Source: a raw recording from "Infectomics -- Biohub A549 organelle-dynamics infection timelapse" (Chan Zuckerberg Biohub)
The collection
Live A549 human lung adenocarcinoma cells carrying a fluorescent organelle reporter were imaged over time on Mantis, a label-free and light-sheet microscope, uninfected or after Zika or dengue virus. With this marker the record lists 12 uninfected and 12 dengue fields.

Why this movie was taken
It is one field of many in the dengue condition (MOI 5), not chosen for what it shows; it may be uneventful. Top panel: TOMM20 fluorescence (green, mitochondria). Bottom panel: label-free phase of the same field, one plane. The listed viral sensor (magenta) shows only background in this well, so these cells appear to lack it, and no channel reports which cells are infected. 33 frames, 24.9 min apart, from 5 h to 18.3 h after infection (taking the archive's 'hours post perturbation' as the first frame); 0.168 µm per pixel. Fluorescence is a projection that may not span the full cell depth, shown at gamma 0.7 with fixed contrast; the brightest parts can saturate. Bleaching, drift and focus are not corrected. Fields of one well can overlap, so they are not independent replicates.

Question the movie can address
Do the mitochondria and the cells' appearance in phase change over these hours after dengue virus was added, and if so how, compared with uninfected fields?

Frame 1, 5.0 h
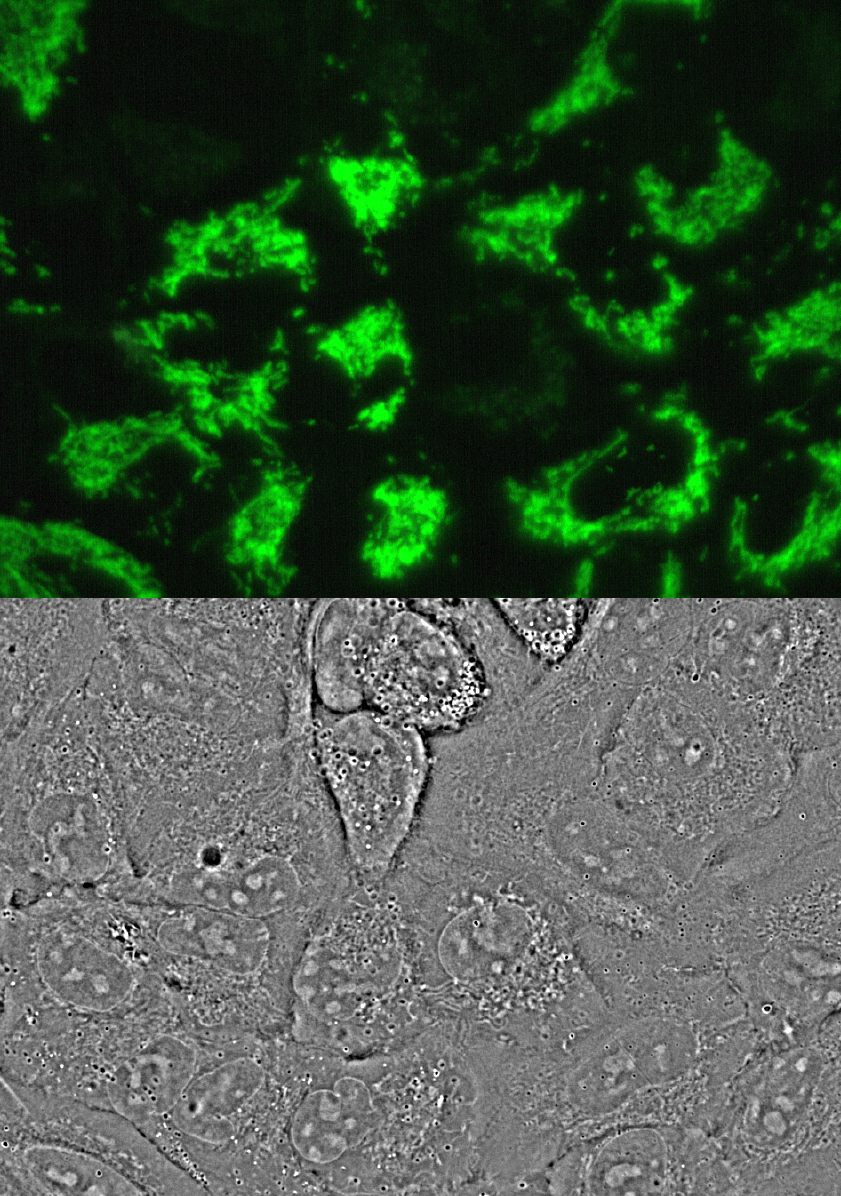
These A549 cells form a nearly confluent sheet of flat epithelial cells, each with a mitochondrial network that constantly fuses, divides and moves along microtubules while supplying ATP and anchoring antiviral MAVS signalling. TOMM20, an outer-membrane import receptor, marks that network; phase shows nuclei, nucleoli, droplets and vesicles through differences in refractive index. Dengue virus enters by endocytosis and replicates on remodelled ER, which touches mitochondria. In other work, its proteins have been reported both to elongate mitochondria by blocking fission and to cleave mitofusins, so the network could shift either way.

At 5 h, infected cells would probably be translating viral protein and starting RNA replication, but nothing here identifies them. Most cells look healthy: they are spread, with smooth nuclear outlines and distinct nucleoli. Their mitochondria crowd beside or partly around the nucleus as short, tangled tubules, with a few separate fragments toward the periphery. Cells differ already: a granule-rich cell near the centre has barely detectable TOMM20, probably from low reporter expression, while the compact, vesicle-filled cells above it stand out from their flat neighbours. One of these holds a dense, bright mitochondrial mass. Such differences could predate infection, so change within each cell, judged against uninfected fields, will matter most.

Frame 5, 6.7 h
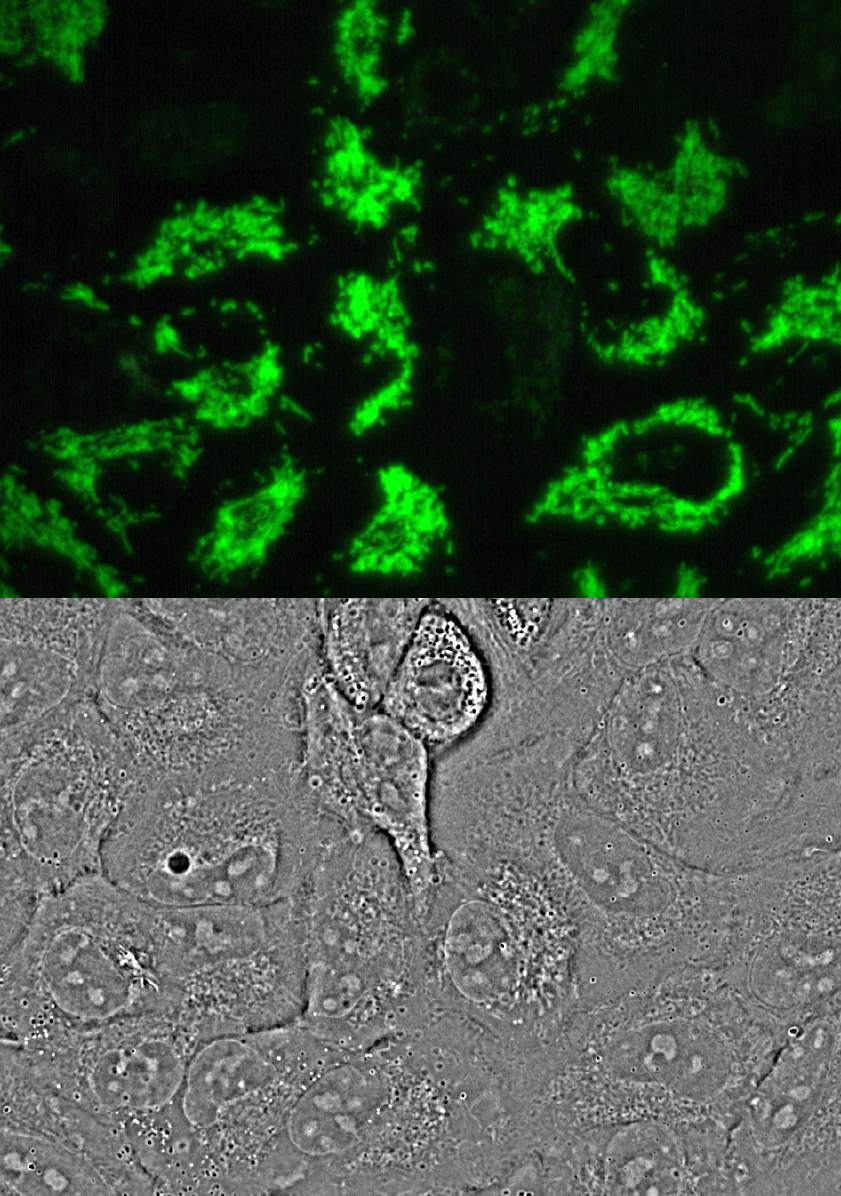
The cells are rearranging their mitochondria rather than losing them, as expected when motors on microtubules and changes in cell shape reposition a living network. In the flat cell toward the lower right, the open perinuclear arc closes into a nearly complete ring by 5.4 h and stays that way. In a cell below the compact group, two separate clusters become linked by a strand along the nucleus at 6.2 to 6.7 h; transport could explain this without fusion. Short rods are easier to resolve in several cells, but sharper focus could explain that, so fission has not clearly increased.

The compact cells are motile: the lowest one tapers into a tail, and a granular, flatter region spreads beside it, probably by protrusion. The granule-rich cell stays nearly TOMM20-negative while keeping a distinct nucleus, which fits low reporter expression better than mitochondrial loss. No cell visibly dies or divides. Such remodelling is ordinary in uninfected A549 cells, so nothing yet points to dengue.

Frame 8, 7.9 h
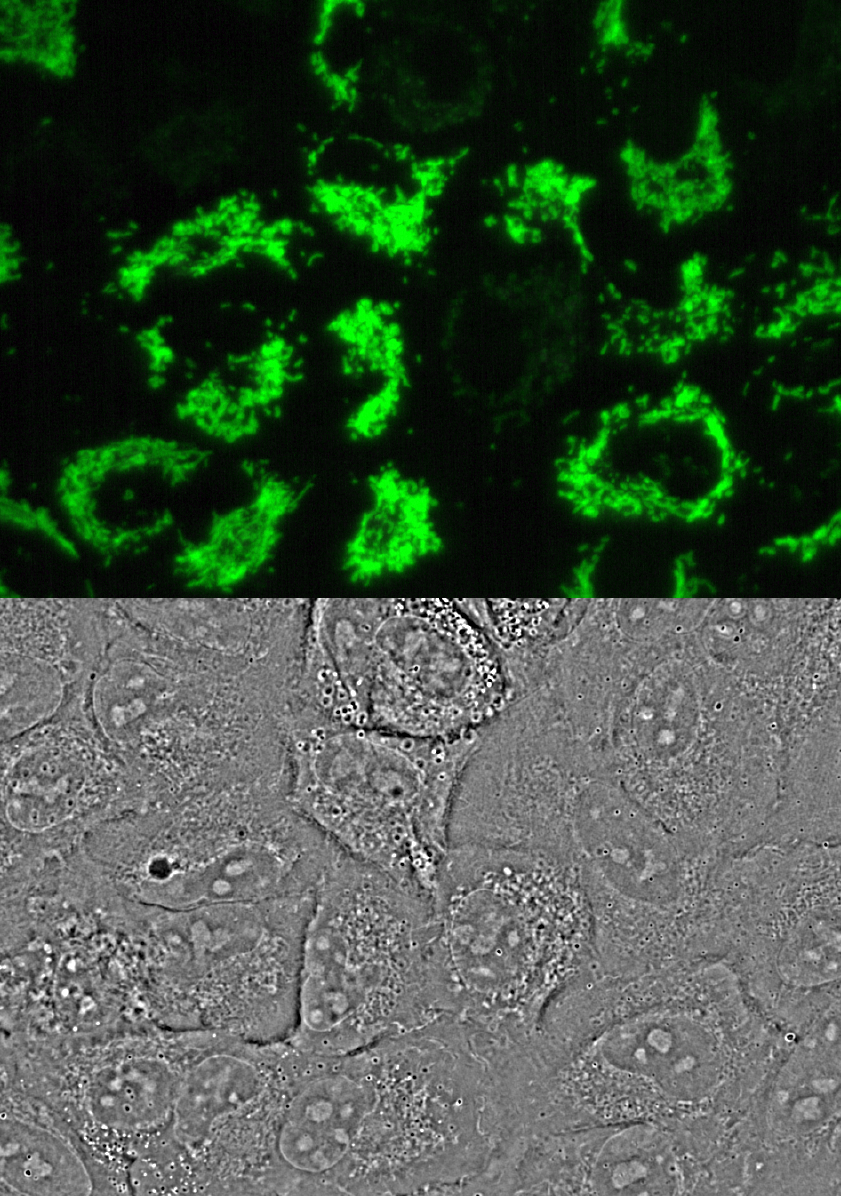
A cell at the left edge most likely dies, and abruptly. At 7.5 h it still has a smooth nucleus with distinct nucleoli, a refractile aggregate beside it and a faint TOMM20 haze; by 7.9 h coarse granules fill its footprint, and nucleus, aggregate and haze are gone. A cell sliding over it would not erase its fluorescence, so sudden lysis fits better, although 25 min could hide brief blebbing. Nothing shows whether it was infected.

The compact cells are spreading back onto the substrate, which lowers their height and draws their mitochondria around the nucleus. The rounded upper cell flattens between 7.1 and 7.9 h and its widened nucleus comes into view, with a faint TOMM20 ring that suggests low reporter expression. The cell below broadens as its tail shortens, and its dense mitochondrial mass opens into an arc. Regained adhesion could explain both.

The lower-left flat cell bends its mitochondria into a C around its nucleus, while the ring-bearing cell draws in a pointed extension. Beside it, an arc has loosened into scattered rods by 7.9 h, from fission or dispersal.

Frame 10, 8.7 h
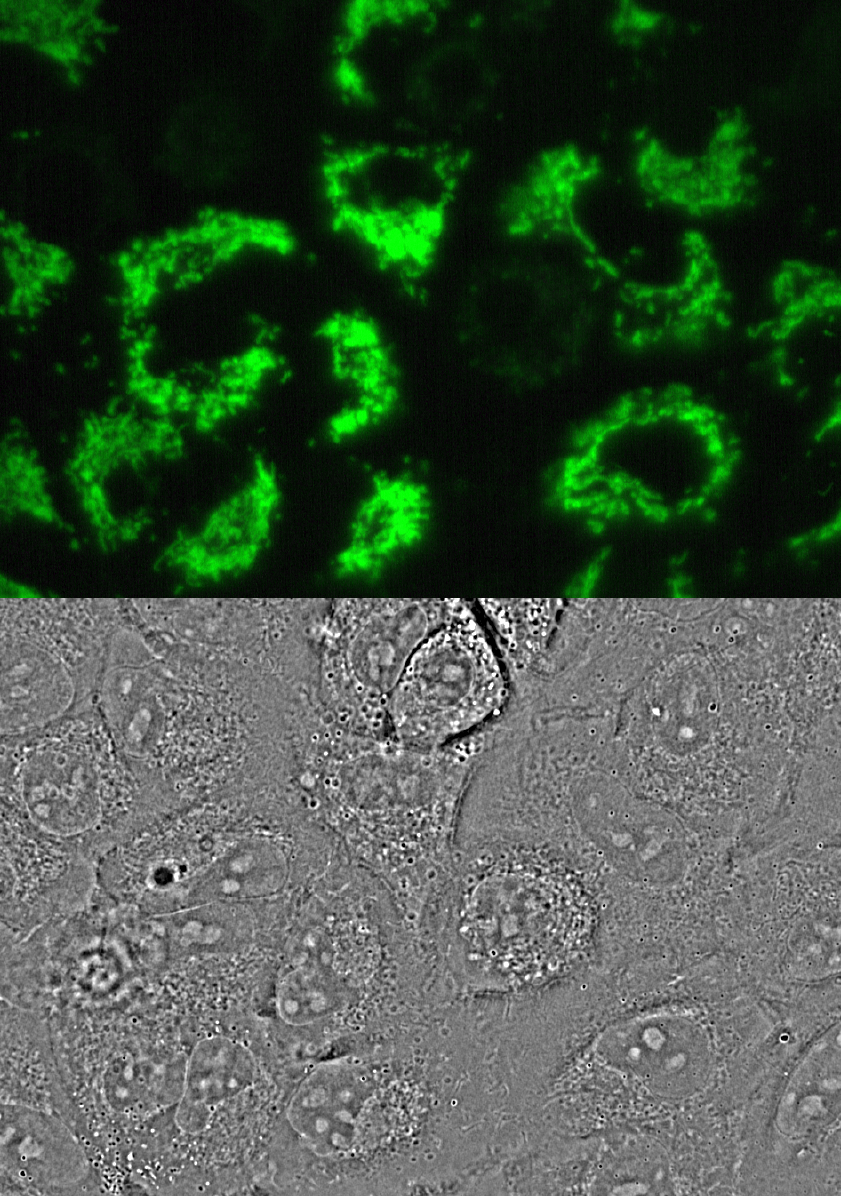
The cells keep pulling mitochondria in around their nuclei. Near the top right, a thin strand reaches along one nucleus and by 8.7 h joins the cluster above it to an arc below; rods that had scattered there have regrouped. On the left, separate patches gather into a continuous arc and touch the arc of the cell above; two nuclei remain, so these are abutting networks, not a shared one. Transport could explain both. Softer focus at 8.7 h makes tubules look thicker, so swelling cannot be inferred.

The upper compact cell contracts again by 8.3 h into a sharply bounded teardrop, so its earlier spreading was temporary. The cell below continues to flatten, and its mitochondria now ring the nucleus. The granule-rich cell rounds up too.

The left-edge cell's granules condense into a refractile rosette, and neither its nucleus nor its faint TOMM20 returns, which supports death. Blurred rings suggest the remains sit above the sheet, while neighbouring mitochondria begin to enter the vacated area, as expected if living cells close over it. In two lower-central cells, granules form compact patches beside nuclei, possibly remodelled membranes or ordinary centrosomal clustering; neither identifies infection.

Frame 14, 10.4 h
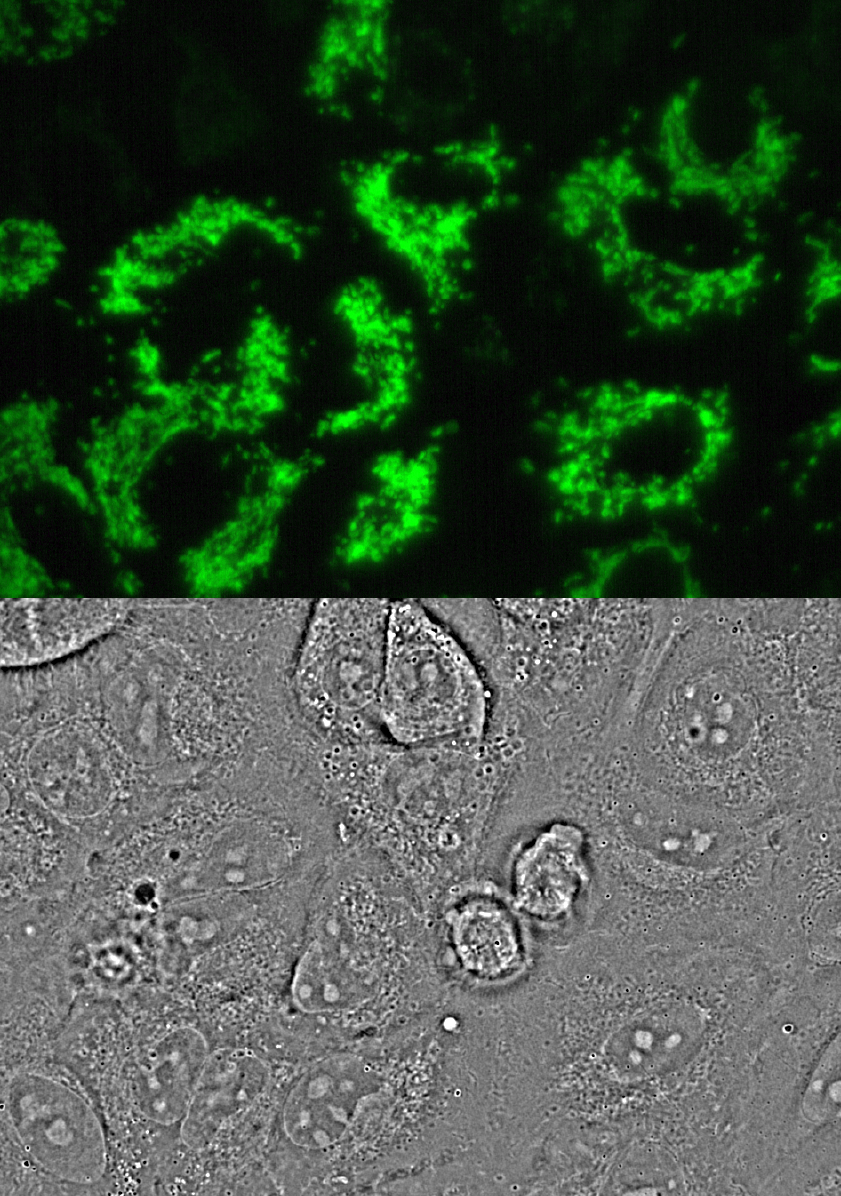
The granule-rich cell most likely divides, which recasts its earlier rounding as entry into mitosis. It pulls in its edges by 9.2 h, becomes a sharply bounded oval by 9.6 h and a compact sphere by 10.0 h, then is replaced by two similar-sized bodies at 10.4 h. Their lumpy surfaces fit blebbing around cytokinesis; apoptotic break-up remains possible until they either spread or shrink. Its faint TOMM20 fades as it rounds, perhaps because mitochondria leave the imaged depth.

A second cell at the top-left edge rounds up by 10.4 h, with fine retraction fibres and TOMM20 scattered into small pieces. This is probably mitosis too, when Drp1 typically drives fission.

Elsewhere, the two left-hand arcs separate by 9.2 h, confirming distinct networks, while the mitochondria of the flattening compact cell loosen. The lower-left pair keeps fine filaments as neighbours show short rods, so no shared shift points to dengue.

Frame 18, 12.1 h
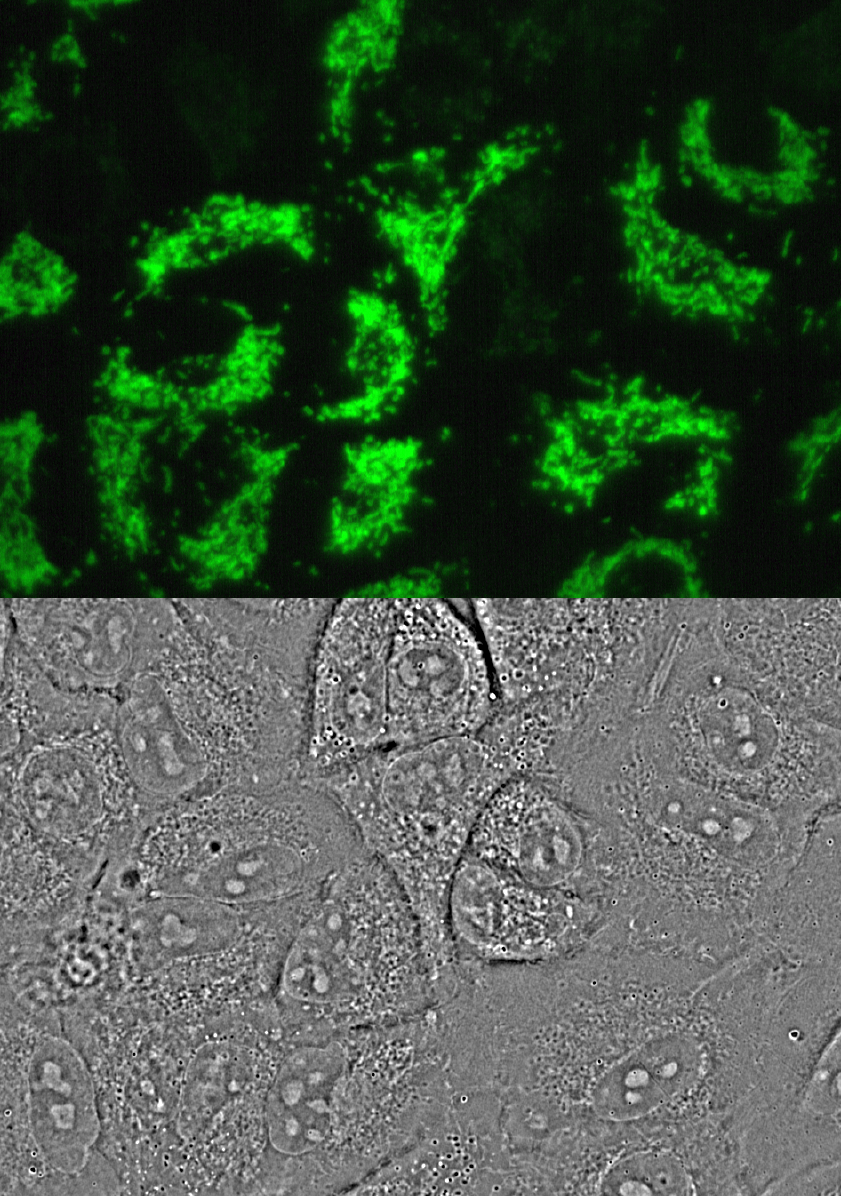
The granule-rich cell has divided, settling the earlier doubt: dying fragments would shrink, but these two bodies smooth and press together by 10.8 h, then spread against a shared border by 11.2 h. By 12.1 h each has a recognisable nucleus, as expected once envelopes reform and adhesion returns. Faint TOMM20 reappears across the pair, supporting low expression and mitochondria flattening back into the imaged depth. Dengue has not blocked division here, though this cell may be uninfected.

The top-left cell loses its rounded form by 10.8 h, but no clear daughter pair follows, so my reading of it as mitosis stays unproven.

Neighbours reposition mitochondria without losing them. The stable lower-right ring breaks open on its lower side after 11.2 h, and the upper-right network gathers along one side of its nucleus. Beside the daughters, the flattened cell draws mitochondria into a strand parallel to the new contact, probably along reoriented microtubules. Short rods look clearer in several cells, but focus varies, so increased fission is not established.

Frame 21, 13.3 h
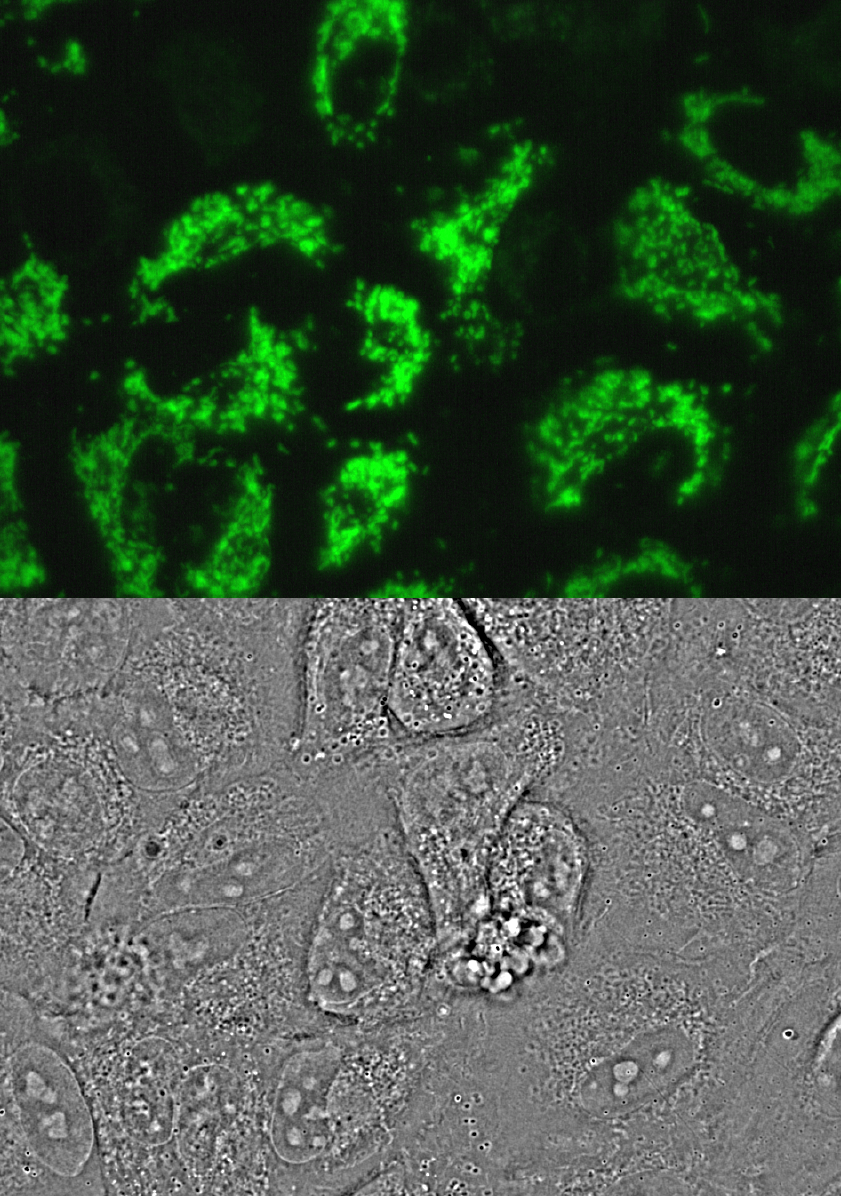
One of the two new daughters dies, probably by apoptosis. At 12.5 h the lower daughter is still spread against its sister; by 12.9 h it has become a sphere surrounded by bright blebs, and by 13.3 h a compact cluster of refractile bodies. In apoptosis, caspases activate actomyosin contraction and detach cortex from membrane, which fits this speed and form. Its sister keeps a recognisable nucleus, so the damage is cell-specific: a mitotic error, spontaneous death or infection could each explain it. Low TOMM20 expression hides any mitochondrial trigger.

The flattened neighbour draws its network into a band, while sparse puncta appear beside the dying cell; these could be its own mitochondria or the daughter's. In the upper compact pair, the left cell's mitochondria open into a ring around its nucleus.

Several networks look more granular, including the lower-right arc, yet the lower-left pair stays filamentous and focus varies, so widespread fission remains unproven.

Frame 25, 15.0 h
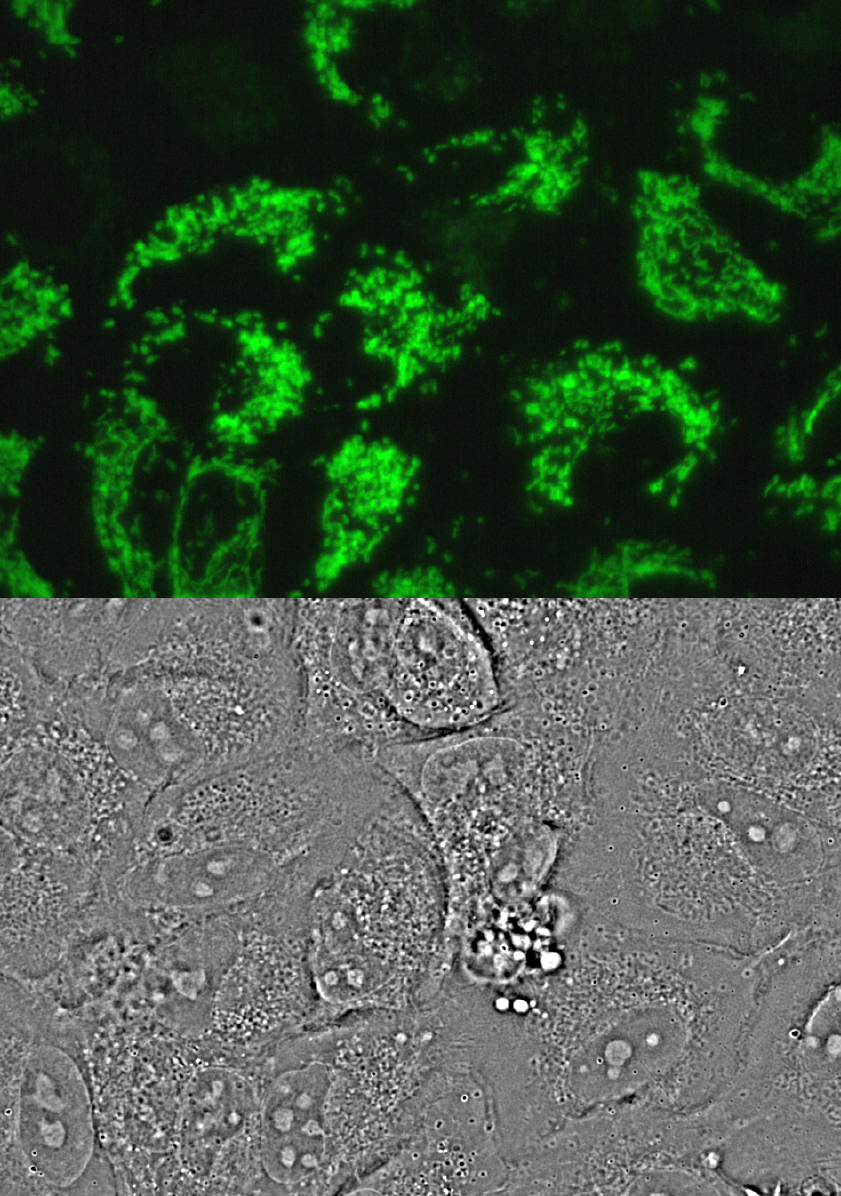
The second daughter changes shape but does not break down. It loses its flat spread by 13.7 h and contracts into a small, sharply bounded body by 14.6 h, yet its nucleus and nucleoli stay visible and no blebs form. By 15.0 h its edge is indistinct as its nucleus and faint TOMM20 haze come to lie against the flattened neighbour, so it is probably sliding partly beneath that cell, though early injury cannot be excluded. Damage therefore still looks confined to its sister, which stays a refractile cluster, with separate bodies below it by 15.0 h, consistent with apoptotic fragmentation.

The neighbour's mitochondrial band thins and parts at 14.6 h, as the daughter moves through that place; its lower remnant comes to abut the network of the cell to the left, which is spreading and dispersing its own mitochondria.

Among the lower-left pair, long filaments become striking from 14.1 h and wrap one nucleus, while nearby cells in the same frames show short rods. That contrast suggests real cell-to-cell differences in fusion and fission, but infection status is unknown.

